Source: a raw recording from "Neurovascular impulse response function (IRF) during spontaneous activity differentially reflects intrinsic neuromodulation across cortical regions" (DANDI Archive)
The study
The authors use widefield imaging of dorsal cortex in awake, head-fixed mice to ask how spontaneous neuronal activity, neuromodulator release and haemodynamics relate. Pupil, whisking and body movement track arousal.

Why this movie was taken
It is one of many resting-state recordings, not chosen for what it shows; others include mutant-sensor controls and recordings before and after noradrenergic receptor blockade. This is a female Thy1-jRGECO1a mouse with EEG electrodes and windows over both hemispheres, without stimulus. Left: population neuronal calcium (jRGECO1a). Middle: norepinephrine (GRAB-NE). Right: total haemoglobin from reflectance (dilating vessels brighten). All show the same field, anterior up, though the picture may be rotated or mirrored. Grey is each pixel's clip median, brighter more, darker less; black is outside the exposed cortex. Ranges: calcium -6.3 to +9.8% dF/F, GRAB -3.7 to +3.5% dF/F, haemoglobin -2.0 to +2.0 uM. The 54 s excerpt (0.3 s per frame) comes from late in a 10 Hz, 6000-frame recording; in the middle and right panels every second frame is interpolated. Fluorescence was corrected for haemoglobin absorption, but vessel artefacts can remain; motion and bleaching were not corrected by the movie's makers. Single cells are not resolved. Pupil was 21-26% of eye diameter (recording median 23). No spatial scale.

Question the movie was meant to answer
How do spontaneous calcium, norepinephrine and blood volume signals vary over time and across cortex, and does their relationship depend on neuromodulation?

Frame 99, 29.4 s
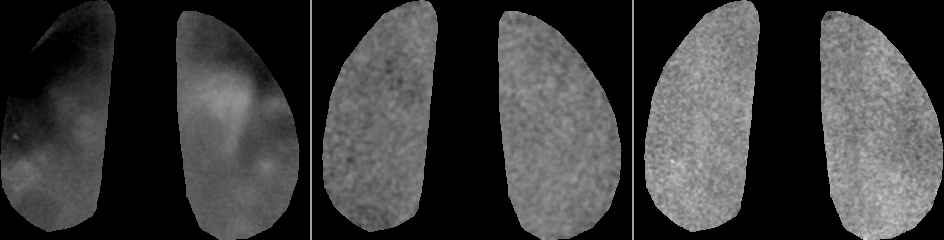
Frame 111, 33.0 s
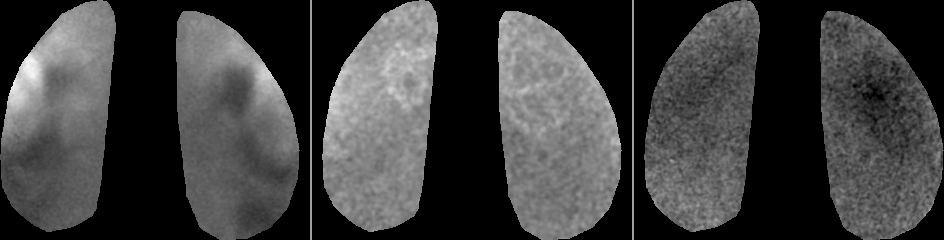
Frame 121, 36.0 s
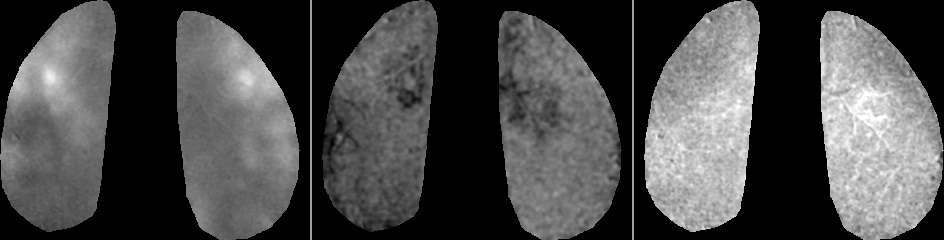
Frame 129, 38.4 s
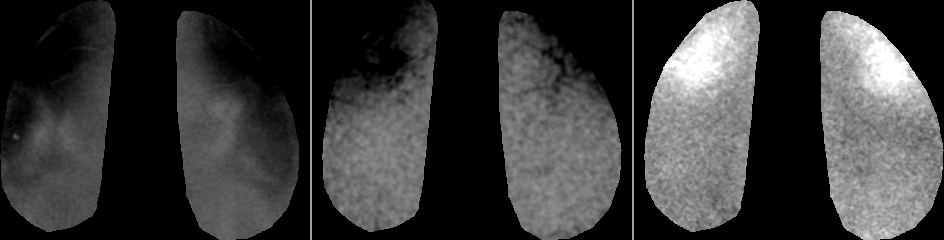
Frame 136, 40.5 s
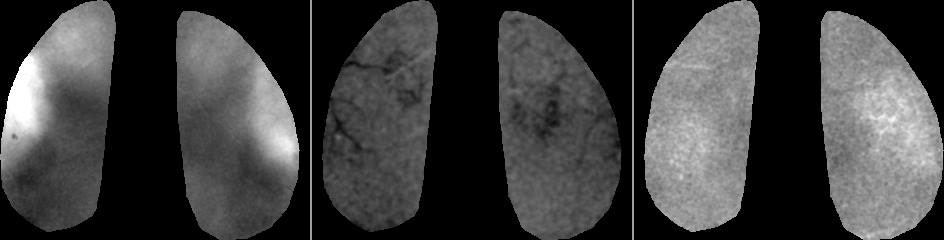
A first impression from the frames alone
GRAB-NE falls with a sharp border matching a local anterior dilation. Seen: at 38.4 s anterior haemoglobin is strongly raised on both sides, GRAB-NE is very dark over nearly the same territory with a rather abrupt posterior edge, and calcium is very low there too. A weaker version recurs at 54.0 s, when calcium is not deeply low. At 29.4 s anterior calcium is equally dark without an anterior haemoglobin rise or GRAB loss, so a calcium trough alone does not produce the GRAB border. Established: locus coeruleus axons project broadly and such an edge is unexpected. Inference: absorption left by an imperfect correction is the leading explanation, but local suppression of release, faster local clearance or a metabolic or pH effect on the sensor are not excluded.

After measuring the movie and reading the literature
Norepinephrine-sensor dimming mirrors local blood-volume rise
When blood volume briefly rose at the front of one resting mouse's cortex, the norepinephrine sensor dimmed over the same patch at the same moment, roughly as a blood-to-sensor relation seen throughout that recording and one other of the same mouse would predict; whether this is leftover blood absorption or a real norepinephrine change could not be settled.

The decisive tests could not be run: raw fluorescence and reflectance are unavailable, and no mutant-sensor recording exists from this mouse. The available control went against an optical cause: at matched local dilations 2 of 2 mutant movies brightened by 0.4-0.5% where this recording dimmed by 2.2%.

What is seen. In one resting mouse a burst of anterior calcium was followed by local blood-volume rise in both hemispheres, and GRAB-NE dimmed over the same territory. Left anterior GRAB fell 3.2% while HbT rose 1.7 uM in 1.2 s; posterior cortex barely changed. The maps mirror each other (r -0.94, -0.88). A mainly left-sided version recurs at 54 s, and a calcium trough at 29.4 s has neither change. The sharp border is not real: the GRAB edge is wider than the blood edge in both hemispheres, and half of the left anterior pixels are clipped to black.

What it means. The event largely follows a relation present throughout the clip. Slopes fitted without it predict -3.8% on the left and -1.9% on the right, slopes from the other run of this mouse -2.9 and -1.1%, against -3.1 and -1.3% observed. Predicted and observed maps agree in sign in 87 of 87 frames, median r 0.69. The slope map repeats in 1 of 1 other run, above 26 time-shifted nulls (0.91 vs at most 0.71). There is no measurable lag at 0.6 s sampling. A spatially fixed, dilation-locked signal, most simply uncorrected absorption, is my leading inference, at about 50%.

What goes against it. A left residual of 2 %/uM would need about three times the correction that shared noise suggests is applied. With cortex-wide GRAB in the model, only two thirds of the event is predicted, while the simple model overshoots. A second GRAB-NE mouse has slopes as steep as -1.6 %/uM, so 2 of 3 GRAB-NE mice and 0 of 2 mutants show it. Two other local dilations in this clip gave little or opposite dimming. The mutants come from other mice and seem differently processed, so they do not settle it. Real local norepinephrine loss is about 28%, metabolic effects 12%; motion is untested because my test failed its positive control.

The source paper was not found; its abstract expects an inverse relation through vasoconstriction. Uneven haemodynamic contamination of widefield GRAB-NE is already published (PMC12119086). What is left is one event and a repeatable coefficient map in one mouse: a caution, not a discovery.

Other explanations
1. Real fall of norepinephrine (release or clearance) over the dilated territory: about 28%. For: 0 of 2 mutant movies dim at matched local dilation and none has slopes near -1.6, while 2 of 3 GRAB-NE mice do; the size exceeds a modest correction error; a third of the event is beyond the joint model. Against: no lead of GRAB over HbT, fixed coefficient map, left-right difference without a difference in global GRAB gain. Steady NE supply with local neurovascular washout or uptake was not tested.
2. pH, flavoprotein or other metabolic change at 470 nm: about 12%. For: event follows a strong calcium burst. Against: calcium adds almost nothing once HbT is included (about 0.02 % per %). Mutants argue against it only if processing matched.
3. jRGECO1a crosstalk: under 3%. The lab's instrument paper gives 3-9% of 470 nm-excited fluorescence; f99 shows the calcium trough without GRAB loss.
4. Motion or focus: about 5%, untested. Body movement was at floor (1.0 mV), but my registration test failed its own positive control (an imposed 1.5 px shift was not recovered), so it counts for nothing.
5. Projection, averaging or excerpting: cannot create the event. Every second GRAB/HbT frame is interpolated, but only real (odd) frames were used; median subtraction, 0.75 scaling and blur cannot dim one region for several frames. Clipping does create the abrupt look. Blur and 0.6 s sampling limit edge and lag precision. The upstream haemoglobin correction could have produced it and is the main unresolved route.

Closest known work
Nearest opened: PMC12119086 (passages): activity-independent GFP shows haemodynamic occlusion comparable to GRAB signals, uneven across cortex, and widefield GRAB-NE1m responses resemble GFP. Same: blood can imitate regional NE signals. Left as new: one spontaneous local event after reflectance-based correction, and a coefficient map repeating across 2 runs of 1 mouse.
PMC11177117 (passages): jRGECO1a plus green GRAB-ACh with 525/625 nm reflectance correction using Monte-Carlo path lengths and 3-9% crosstalk. Similar optics; that this dataset used the same code is inferred. Differs: acetylcholine sensor; no such event in the passages read.
PMC10238096 (not opened, abstract): noradrenergic axons carry a state signal coordinated across dorsal cortex.
PMC11134306 (not opened, abstract): heterogeneous NE dynamics at cellular scale in prefrontal cortex.

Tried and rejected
Sharp border: edge is broader than HbT in 2 of 2 hemispheres. Calcium as direct driver: no. Mean-subtracted local regression gave only -0.64 %/uM, weaker than the high-pass estimates. Slope-map match: smooth maps give time-shifted nulls up to 0.71, and anatomy warping between mice was a crude bounding-box fit. Mutants have shallow negative anterior slopes (-0.14 to -0.31 %/uM), so their positive sign holds for mean-subtracted local change, not every measure. Image drift: test invalid, positive control failed. Best lag in the other run was -0.1 to +0.2 s in 3 of 4 regions and 1.9 s (weak r) in the fourth. My earlier wording that the steep relation was mouse-specific is withdrawn after a check.

